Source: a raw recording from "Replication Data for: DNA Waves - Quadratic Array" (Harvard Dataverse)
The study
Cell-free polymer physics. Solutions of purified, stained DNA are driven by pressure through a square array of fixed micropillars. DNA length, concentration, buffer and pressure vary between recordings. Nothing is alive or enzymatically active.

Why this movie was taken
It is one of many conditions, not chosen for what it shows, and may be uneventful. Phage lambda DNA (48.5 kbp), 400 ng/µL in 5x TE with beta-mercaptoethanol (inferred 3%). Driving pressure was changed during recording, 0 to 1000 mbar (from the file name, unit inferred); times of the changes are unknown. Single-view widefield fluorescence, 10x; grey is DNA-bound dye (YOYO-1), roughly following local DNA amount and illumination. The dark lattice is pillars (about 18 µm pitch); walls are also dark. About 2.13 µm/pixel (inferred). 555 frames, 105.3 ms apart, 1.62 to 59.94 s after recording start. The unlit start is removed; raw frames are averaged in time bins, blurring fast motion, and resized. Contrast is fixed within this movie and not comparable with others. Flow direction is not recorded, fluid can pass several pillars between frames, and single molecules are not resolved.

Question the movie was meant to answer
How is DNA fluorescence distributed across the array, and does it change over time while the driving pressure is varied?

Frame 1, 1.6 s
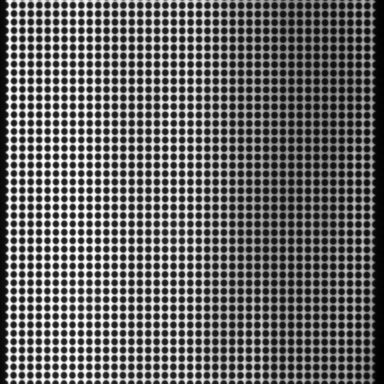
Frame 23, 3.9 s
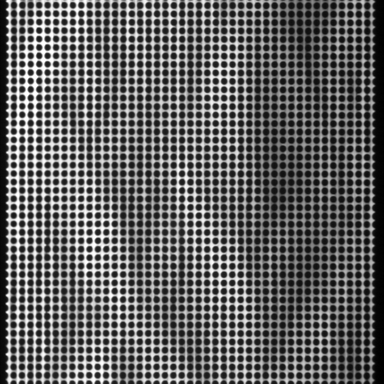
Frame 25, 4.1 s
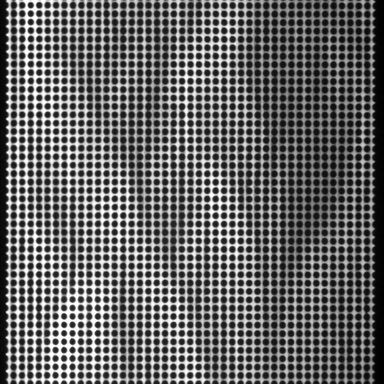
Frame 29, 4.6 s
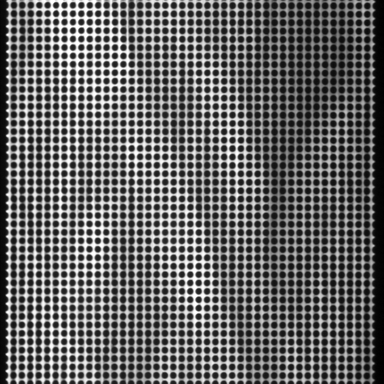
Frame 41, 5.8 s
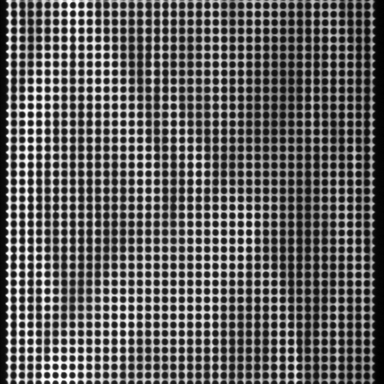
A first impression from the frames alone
Whole-field dimming of about 5% precedes dead-zone depletion at every onset. Frames (measured in the notes): fluorescence falls by about 5% everywhere when motion begins, before gaps between successive pillars are clearly depleted, in all three cycles. Patches moving DNA from lane to lane would not by themselves dim the whole field. Knowledge: intercalated dye dipoles are oriented relative to the DNA axis, so aligning coils can change detected signal, and pressure can deform a soft channel or shift focus. Inference: the dimming could be an optical sign of collective coil stretching or alignment, which this movie otherwise cannot resolve. It could equally be early unresolved depletion, DNA leaving the imaged depth, or a pressure-induced focus shift.

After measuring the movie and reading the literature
DNA solution dims between pillars as flow starts
In all three flow starts of one movie, the glow of a dense DNA solution among tiny pillars dropped by about 6 to 8 percent within 0.3 seconds, beginning in the narrow passages beside the pillars; DNA coils lining up with the flow is the likeliest reason, but that cause was not tested.

The cause proposed here could not be tested. There is no polarised channel, free-dye control, measure of DNA amount or pressure trace, and only one movie.

What is seen: in 3 of 3 flow starts, the solution dims before the sheltered gaps between successive pillars are strongly emptied. Mean fluorescence falls 5.8, 7.0 and 7.5% within two to three frames, against at most 0.16% over three frames at rest.

"Everywhere" needs correcting. In the first moving frame only the throats between side-by-side pillars clearly dim (2-5%); pores between four pillars and gaps stay within 0.5% of baseline. Site by site, the throat was the most dimmed of the three places at 1696, 1346 and 1513 of 1764 sites, against 730, 703 and 892 just before onset. A frame later throats are down about 10%, pores 4-6% and gaps 3-9%. Gaps then bottom out 32-40% below baseline while throats rise to or above theirs. So throats dim first, then DNA redistributes from gaps into lanes.

Artefacts fit poorly. Simulated defocus dims throats and gaps equally and brightens pillars, which is not seen. A lamp change would dim pores. Lattice shift is below 0.1 pixel. Frame averaging can blur the sequence but not select throats, and other gamma values keep the order.

Is DNA lost, or only light? An entering front is not seen in the first frame, and the dip is deepest at mid-throat, unlike wall depletion, within poor resolution. At rest, gaps regain 12-15% while the total changes by 0.2% or less. Against this, totals swing about 7% once waves run, 3 of 152 such windows fall as far as an onset, bands differ by 3-6% within four frames, and totals rise 2-9% in slowing flow. Real DNA loss is therefore less likely, not excluded.

I favour alignment at about 60%. Throats are where entering coils are drawn out. Dipoles of an intercalator lie perpendicular to DNA (SYTOX Orange), so alignment in the image plane tips some towards the viewing axis; a minimal model gives 10% loss at order 0.3-0.4. The lane minimum has a tail on one side; if flow follows the upward-moving waves, this is entrance stretching carried downstream (inferred).

The nearest paper I opened, PMC10893274, reports polarisation rising with flow in the same kind of array. What remains new is the brightness dip at start-up and its throat-first order, in this movie only. The source paper could not be opened. The dataset's polarisation-split recordings could test it, if any includes a flow start: summed intensity should dip as polarisation rises.

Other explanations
1. Net DNA loss from the field or dilute solution entering (about 17%). For: DNA amount is unmeasured, totals swing about 7% during waves, and row/column differences of 3-6% appear by frames 3-4 of each onset. Against: even rows and unchanged pores in the first frame.

2. Cross-stream or depth migration at throats, with light partly hidden near pillars (about 13%). For: strongest in throats. Against: the dip is deepest at mid-throat (resolution-limited); redistribution at rest conserves the total.

3. Pressure-induced focus or height change (about 3%). A 0.5 px blur dims gaps and throats equally (0.936, 0.936) and brightens pillars to 1.025; observed throats 0.950, gaps 0.995, pillars 0.983. Lattice shift is at most about 0.08 px; a 0.05 px shift changes sites by at most 0.2%.

4. Lamp, bleaching, saturation or processing (about 2%). Pores stay at 1.000; unsaturated sites agree; no exact duplicates. Time averaging shortens or blurs the sequence but cannot by itself dim throats alone. Undoing gamma with exponent 1.0 or 1.6 instead of 1.25 changes first-frame throats to 0.960 or 0.937 (onset 1) but keeps the order at all three onsets. Black-level offset changes the size, not the order (totals).

5. Other stretch-linked dye photophysics (about 5%): not separable from orientation here.

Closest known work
NEAREST, opened: PMC10893274 (passages). Same lab, lambda 400 ug/mL, YOYO-1, quadratic arrays; polarisation rises with flow and dark low-DNA regions form in gaps along the flow. Left as new: a drop in total, unpolarised brightness at flow start, throats first, gaps after; not described in the passages read.

PMC10603618 (opened, passages): triangular pillars, depleted zones, tau = 1.43 s. No start-up dimming in the passages read.

PMC6795901 (opened, passages): SYTOX Orange dipoles perpendicular to stretched lambda DNA. Supplies the mechanism; no flow, another dye.

PMC12473322 (opened, passages): shear birefringence of semi-dilute calf-thymus DNA. Same: flow orients DNA optically. Differs: 7-16 mg/mL, no dye.

PMC8659492 (opened, passages): FRET-polymer emission changes under shear. Different mechanism and polymer.

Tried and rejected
Focus change, lattice shift, illumination, saturation, repeated frames, gamma choice and a first-frame inlet front were tested and do not fit. I first read the lane asymmetry as 'downstream of the throat', assuming downward flow; wave tracking showed upward motion, so the minimum lies on the presumed entrance side. Flow direction stays inferred. Stop-flow recovery failed as a relaxation test: gaps, throats and pores vary non-monotonically for many seconds and the total rises 2-9%, which I cannot explain fully. Conservation of the total during active waves failed as a control.

